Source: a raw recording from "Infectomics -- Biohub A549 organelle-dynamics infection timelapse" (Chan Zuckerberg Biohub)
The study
Live human A549 lung adenocarcinoma cells carrying fluorescent reporters were filmed over time on Mantis, a correlative label-free and light-sheet microscope, uninfected or infected with Zika or Dengue virus. With this marker pair the record lists nine uninfected fields (well C3) and nine Dengue fields, MOI 5 (well B4).

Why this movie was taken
It is one uninfected control field from well C3 (no virus or vehicle added), for comparison with infected wells. It was not chosen for what it shows and may be uneventful. Top: light-sheet fluorescence, green = H2B (nucleus), magenta = CAAX (plasma membrane). Bottom: label-free phase of the same field, one plane. No channel reports infection. 44 frames, 27.9 min apart, from 4.5 to 24.5 h after the other wells were infected (taking the archive's 'hours post perturbation' as the first frame); 0.201 µm per pixel. Fluorescence is a projection that may not span the cells' whole depth, shown at fixed contrast with gamma 0.7; the brightest parts can saturate. Bleaching, drift and focus are uncorrected. Fields of one well can overlap, so they are not independent replicates.

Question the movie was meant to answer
How do the nuclei, plasma membranes and overall appearance of uninfected A549 cells behave over about 20 h, as a baseline for infected cells?

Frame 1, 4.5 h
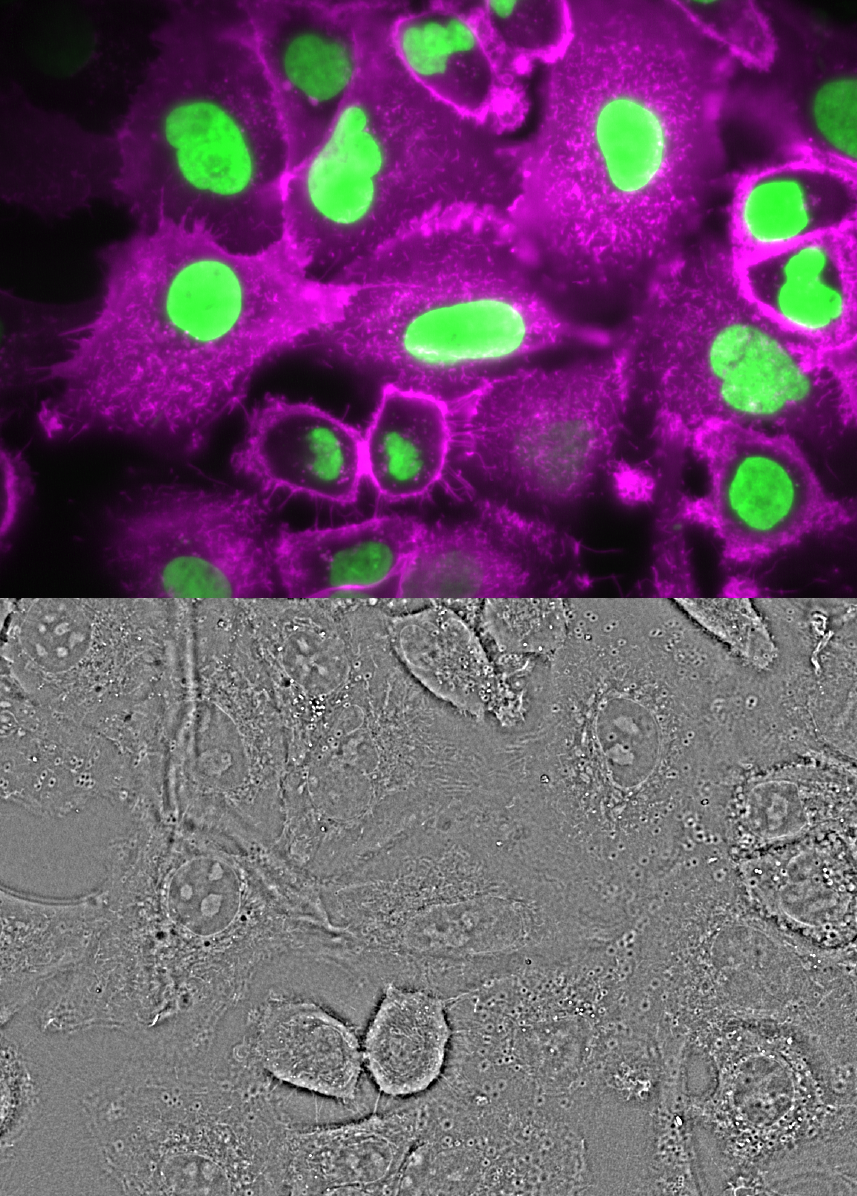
These are A549 cells, a lung adenocarcinoma line that grows as a spreading, motile epithelial sheet and keeps dividing. H2B is built into nucleosomes, so it reports chromatin and nuclear shape. The CAAX motif is lipid-modified and anchors its reporter to the inner face of the plasma membrane, outlining edges, protrusions and contacts. With no virus added, the cells should show the ordinary growth, movement and division against which Dengue-driven changes can be judged.

The layer is not yet closed, with bare gaps between cells. Most cells are in interphase: they lie flat, with smooth or lobed nuclei and, in phase, distinct nucleoli surrounded by granular, organelle-rich cytoplasm. CAAX speckles and short threads over the flat cells probably mark microvilli, small folds and some internal vesicles. Nuclear H2B ranges from faint to saturated, most simply because reporter expression differs between cells.

In the centre, two compact cells touch at a narrow point, have small, irregular nuclei and hold the substrate by fine fibres. They are probably daughters that have just divided and are starting to respread, though the division itself preceded the movie. The tall pair sharing a broad border near the upper right may be slightly older sisters. No cell shows condensed mitotic chromosomes.

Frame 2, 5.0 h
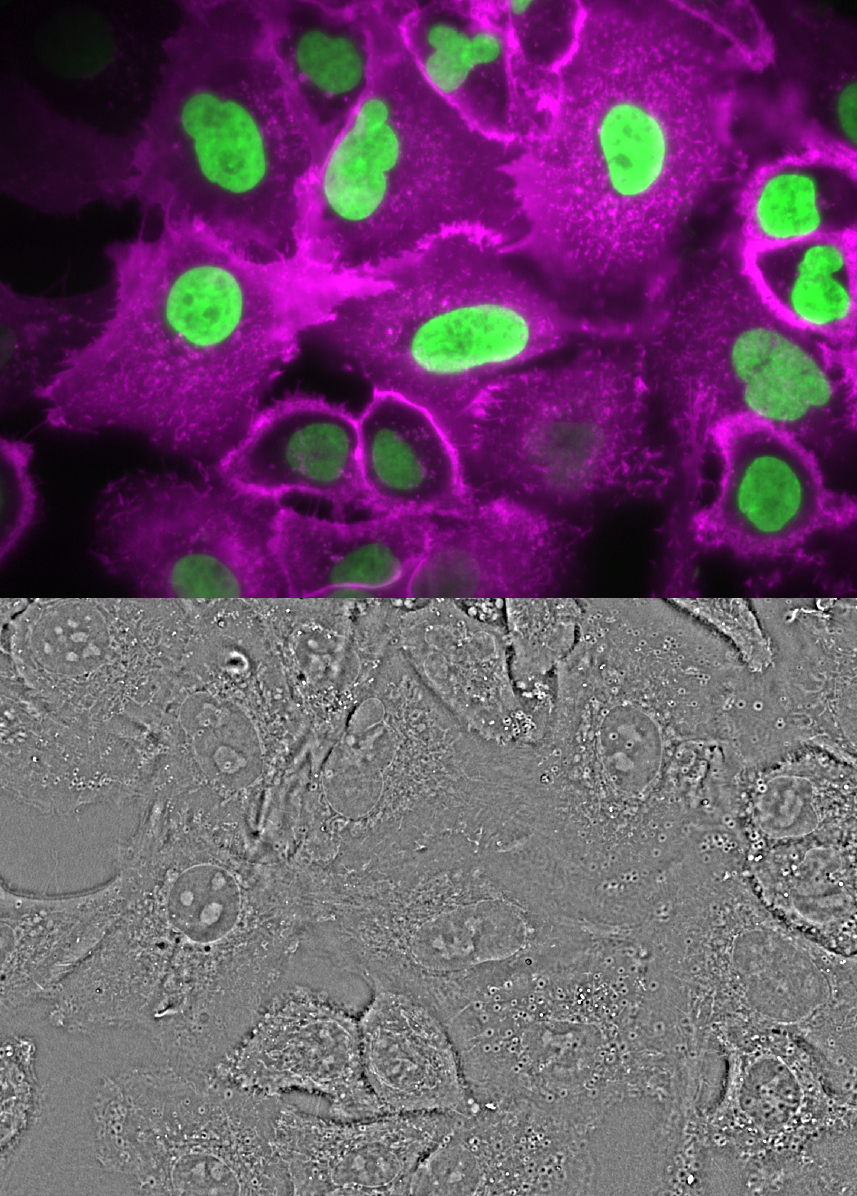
The central pair is leaving mitosis and re-entering interphase, which strengthens the reading that they are new daughters. In under half an hour, their small, irregular nuclei have become larger, smoother ovals with more evenly spread, weaker H2B. This fits chromatin decondensing while nuclear import swells the reformed nucleus. Only part of the dimming can be decondensation, because H2B is also weaker in many interphase nuclei, probably from bleaching or a focal shift; the growth in nuclear area is the firmer evidence.

The daughters are respreading at the same time. Their bodies flatten and widen, most of the fine fibres around them give way to broader margins, and their pinpoint contact becomes a long shared border. New integrin adhesions and actin-driven protrusion probably power the spreading, while cadherin contacts may extend the border.

The tall pair near the upper right has barely flattened, so its age remains uncertain. Neighbouring flat cells mainly reshape their ruffled edges, and gaps persist.

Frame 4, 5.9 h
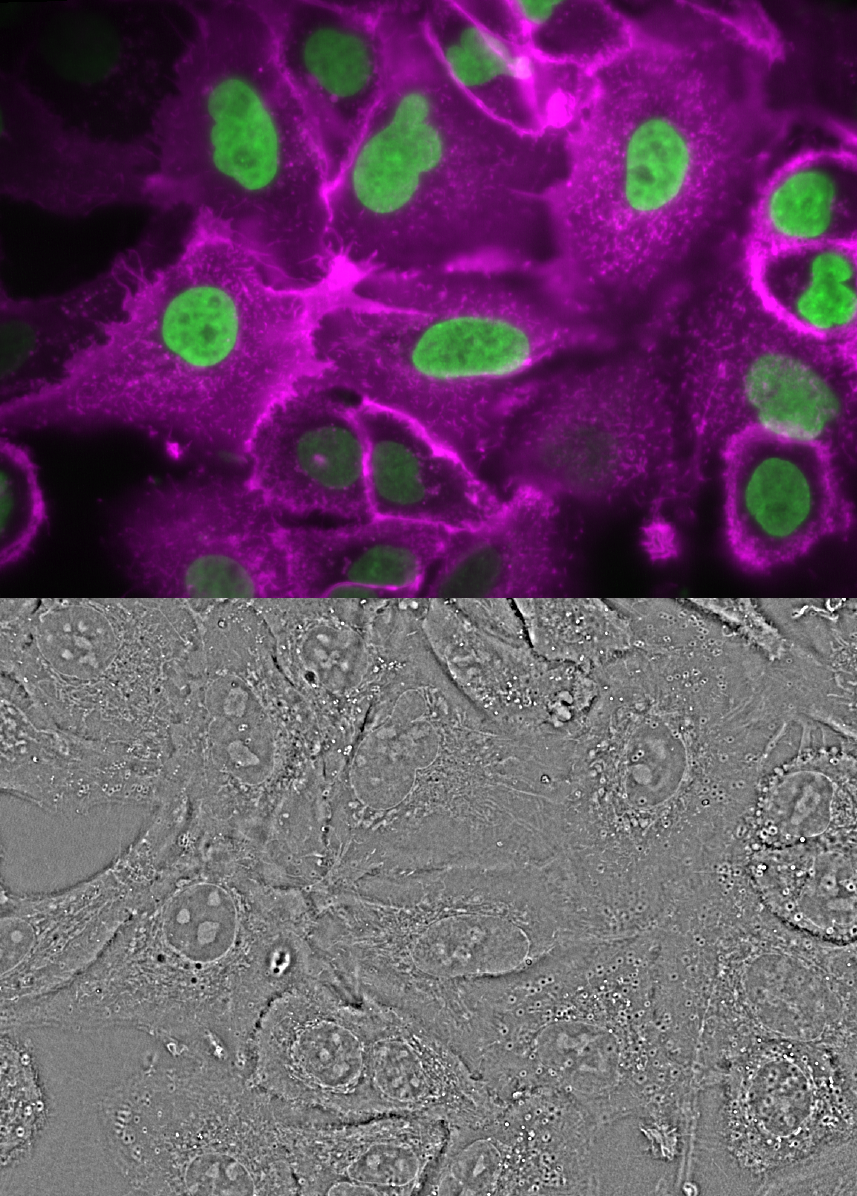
The two daughters keep spreading and are joining the sheet. Their bodies become lower, with gentler phase contrast, and the bare gap above them shrinks to a small slit as their margins meet the neighbours' edges. They keep a continuous shared border, and their nuclei now show clear outlines and nucleoli in phase, consistent with early G1. Actin-driven protrusion probably advances the edges, though neighbours may also be moving in.

The flat cell to their upper left is redistributing its membrane. Its broad, CAAX-rich lamella toward the central oval-nucleus cell narrows to a bright star-shaped knot where several cells meet, while its opposite end stretches into open space. This suggests retraction on one side and protrusion on the other, although overlapping membranes would also brighten the knot.

The compact lower-right cell loses its spiky margin and rounds up somewhat, but its H2B stays smooth, so mitotic entry is not shown. The tall pair remains tall. H2B continues to dim in many interphase nuclei, most simply from bleaching.

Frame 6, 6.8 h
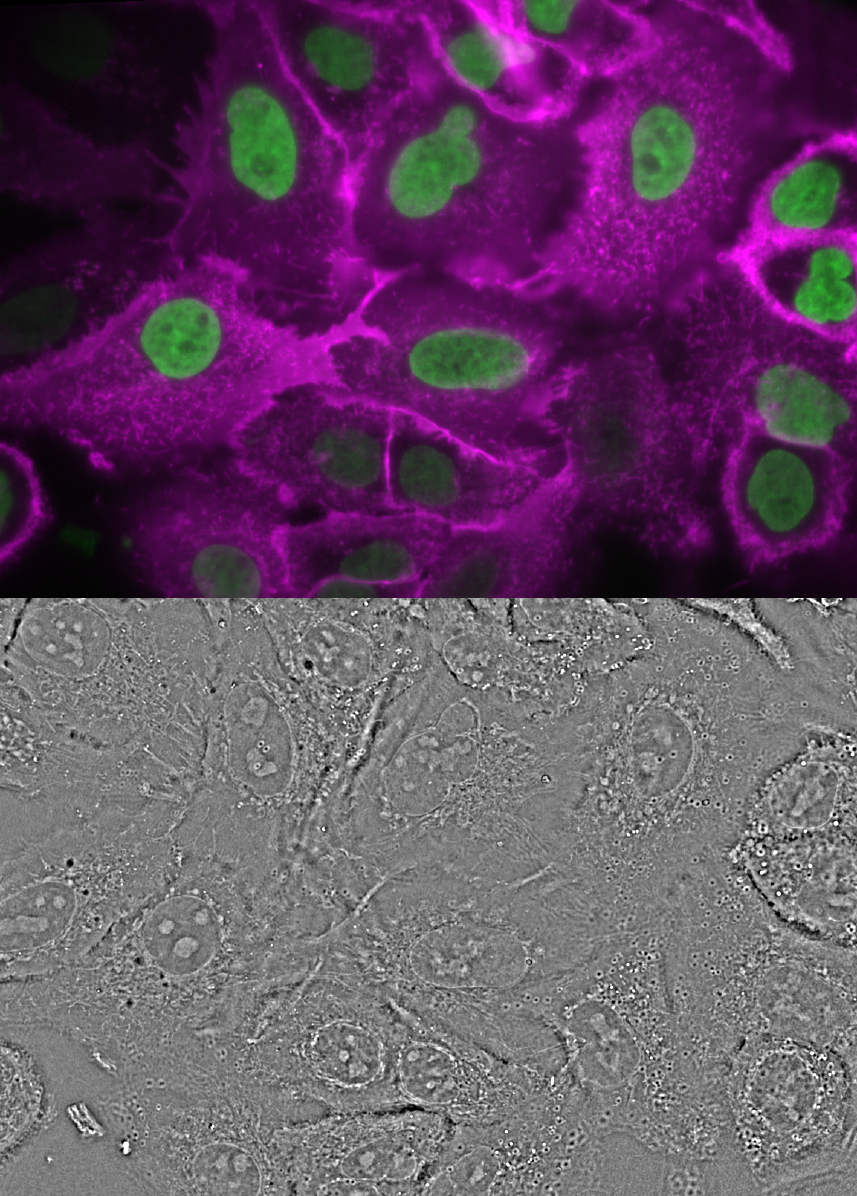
The sheet is filling its gaps through cell movement and spreading, with no cell entering mitosis. At the left, the gap below the uppermost cells closes in label-free phase, and weak CAAX now crosses most of it as a faint-H2B cell shifts inward. A thin lamella probably covers the space.

The two new daughters flatten further as the slit above them seals. Their shared border straightens into a thin CAAX line, consistent with a maturing contact under tension, though tension was not measured.

The flat cell beside them continues its reshaping: its nucleus moves away from the star-shaped knot, which is drawn out into a slender branched arm. This favours retraction, with adhesions probably still anchoring the tip. Above it, the cell with the elongated nucleus shifts the opposite way, leaving spiky fibres along its trailing margin.

The compact lower-right cell regains a fringed, broader margin while its H2B stays smooth, so its earlier rounding was probably transient contraction rather than mitotic entry. The tall pair barely changes.

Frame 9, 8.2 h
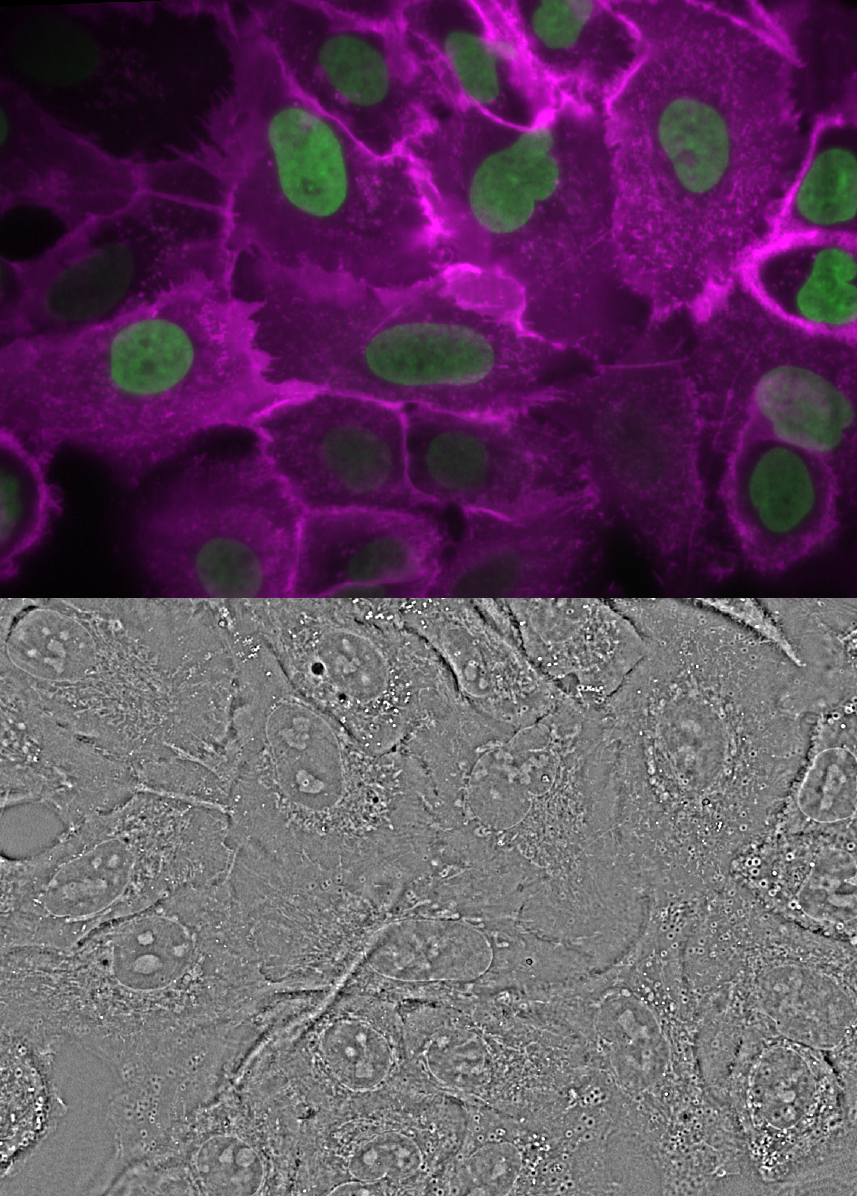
The flat cell left of centre completes its retraction. Its branched arm thins to a tether by 7.3 h and has let go by 7.8 h, leaving a jagged edge farther back. This supports the idea that tip adhesions had been holding it, with actomyosin contraction probably pulling. The central oval-nucleus cell moves into the vacated space: its nucleus shifts the same way and lengthens, and CAAX-labelled lamella now covers the former tether site.

Above it, the lobed-nucleus cell and its speckled neighbour shift together and close the dark gap between them. Where the lobed cell meets the central cell, a CAAX-rich patch becomes a rimmed oval without H2B, probably a ruffle, macropinocytic cup or overlapping lamellae.

Filling is reversible: a bare hole opens at the far left as the faint-H2B cell moves inward. The daughters' shared border now curves, so its earlier straightness was weak evidence for tension. No cell enters mitosis.

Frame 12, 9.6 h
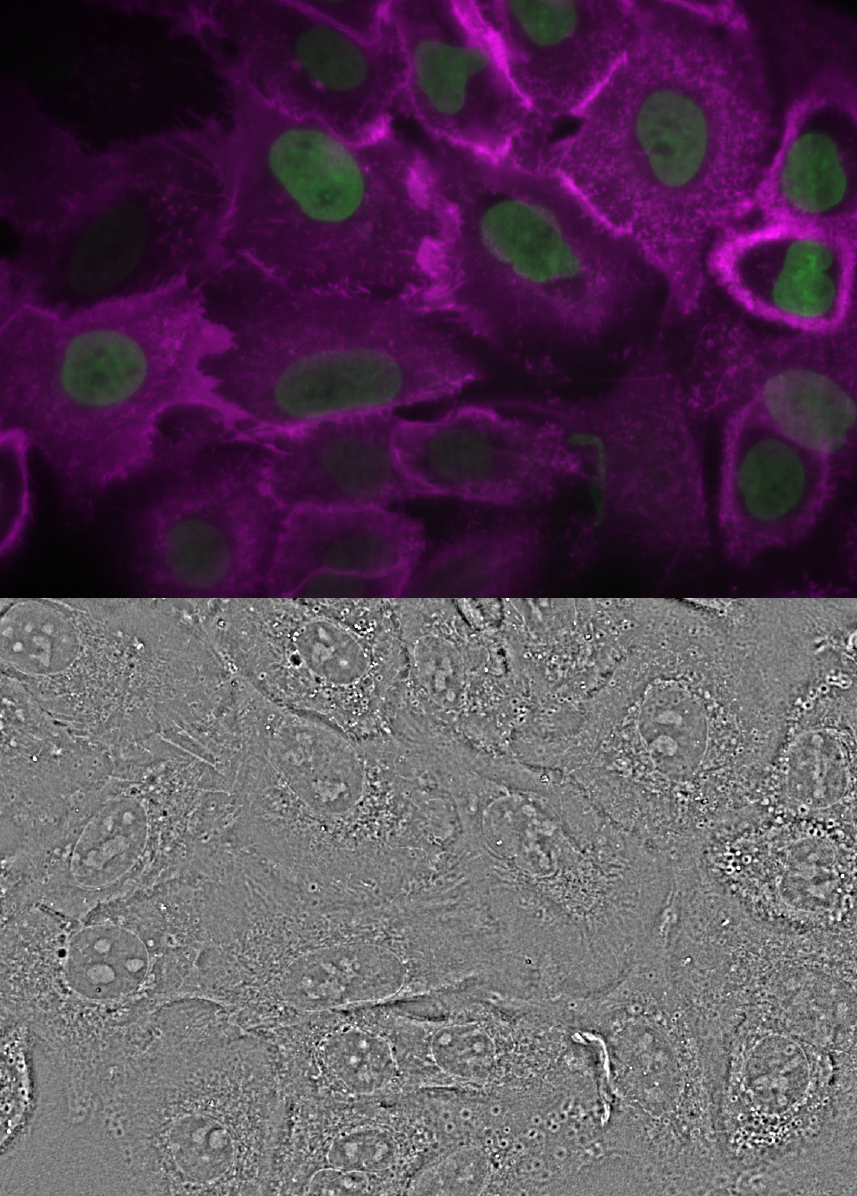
The lobed-nucleus cell is migrating toward the lower right, and its nucleus turns as it goes. At 8.7 h one small lobe stands out on a narrow neck. Over the next hour the whole nucleus swings through about a right angle: the lobe is carried from its upper end to the side by 9.2 h and to the lower-right, leading end by 9.6 h, where it lies close against the main body. It keeps its H2B throughout, so nothing shows chromatin being lost. Cytoskeletal pulling on the nuclear envelope probably supplies the torque, and may also bend the lobe on its neck, though this movie reports no forces. In phase, a broad curved margin lies ahead of the nucleus, probably a lamella too thin or out of focus for strong CAAX signal.

The central oval-nucleus cell shifts the other way, and its trailing end tapers. The rimmed CAAX oval unfolds into streaked sheets, then fades, favouring ruffles or overlapping lamellae over a macropinocytic cup.

The right daughter briefly extends a fan-shaped front, then retracts it; its border bows into its sister. The far-left hole largely closes again. No cell shows condensed mitotic chromosomes.

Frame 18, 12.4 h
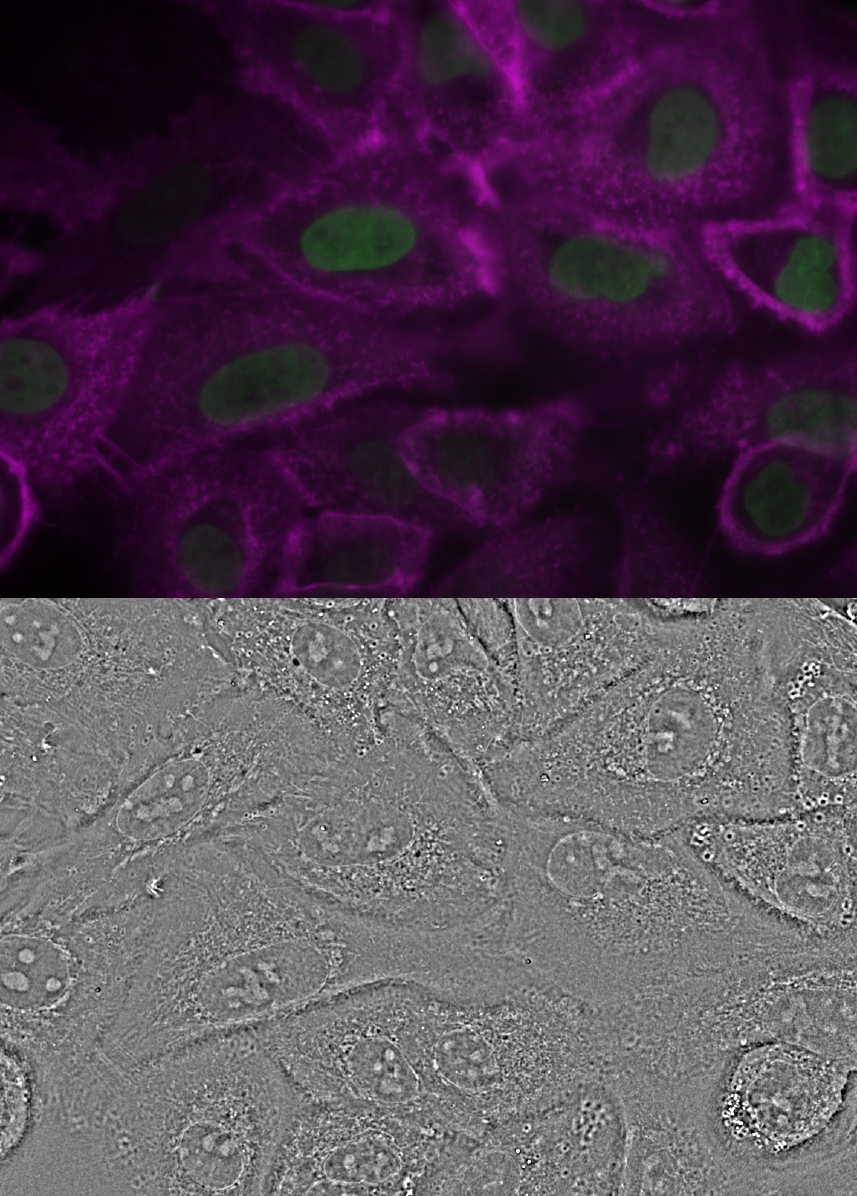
The sheet is rearranging by cells sliding past one another. Between 9.6 and 12.4 h the lobed nucleus travels about 16 µm rightward. The cell on its left, the one from above whose elongated nucleus has become oval (from here the upper oval-nucleus cell), moves about 15 µm down and rightward, and the faint-H2B cell at the left also shifts rightward. The central oval-nucleus cell and the flat cell beside it move about 15 and 14 µm the opposite way. Opposed motion rules out stage drift as the main cause. Each cell is probably crawling on its own lamella and adhesions while its contacts remodel; the upper oval nucleus also turns as it moves.

The lobed nucleus keeps its small lobe on the side facing its travel from 10.1 to 12.4 h and turns little further, so its fast rotation has ended although the cell still migrates.

The lower member of the tall pair finally changes shape: its rounded outline becomes angular from about 11 h, consistent with adhesions or contacts pulling out its corners as it begins to spread. The compact lower-right cell instead rounds up again, gaining strong phase contrast by 11.9 h. Its H2B stays smooth, so this is not yet evidence of mitosis.

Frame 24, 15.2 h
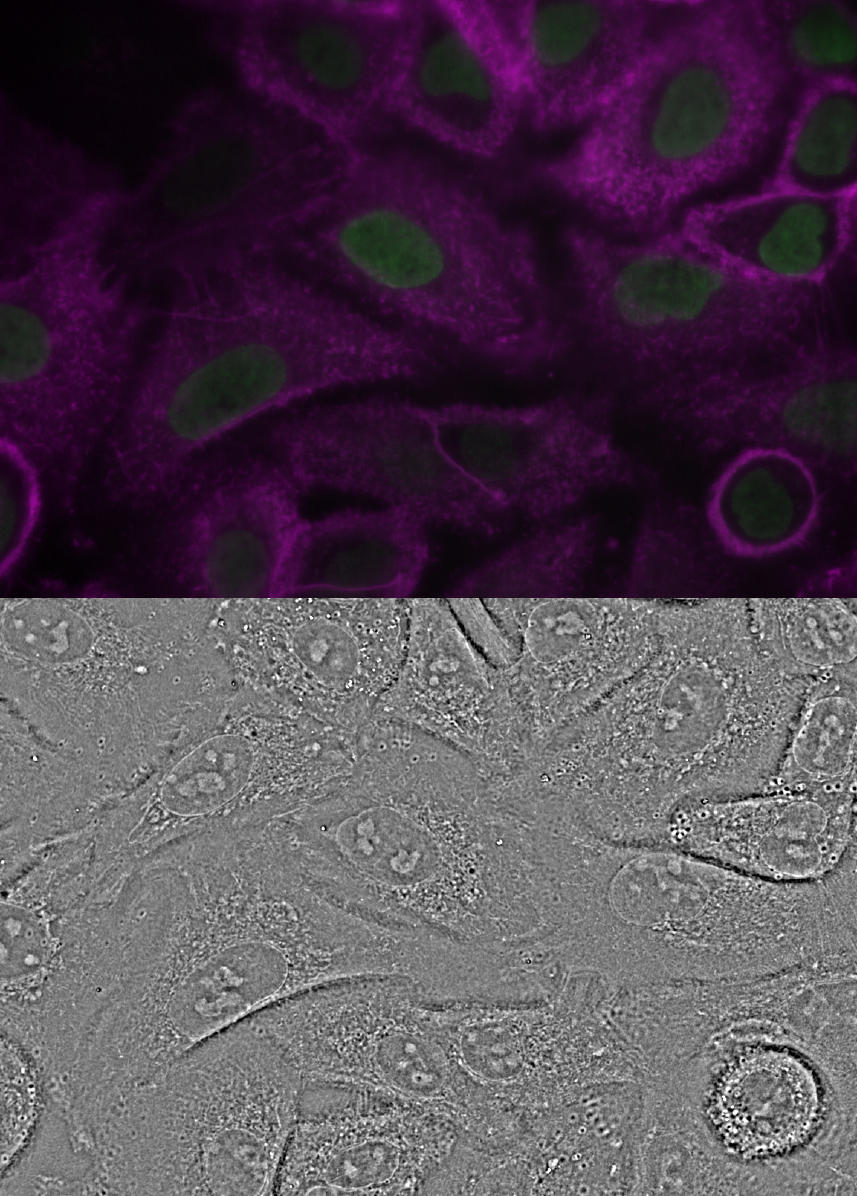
The compact lower-right cell has now rounded almost completely. Between 13.8 and 14.3 h its angular, tethered outline gives way to an even CAAX ring, with strong phase contrast all round, while the nucleus it had been overlapping moves away. Cortical actomyosin tension and weakened adhesion probably drive this. It could precede mitosis, but at 15.2 h the H2B is still smooth and the nucleus intact, so the cell could equally be contracting or loosening from the substrate.

The upper oval-nucleus cell keeps advancing rightward and down as its nucleus tilts. Its CAAX-rich front thins by 14.3 h to a narrow rim and then fades, consistent with upright ruffles giving way to a flat lamella. The lobed-nucleus cell moves the same way.

The lower tall cell reverses part of its spreading: by 15.2 h its lower margin has pulled back, leaving fine, probably retraction, fibres, and one end tapers. The daughters' border sharpens to a thin line, so they remain closely apposed.

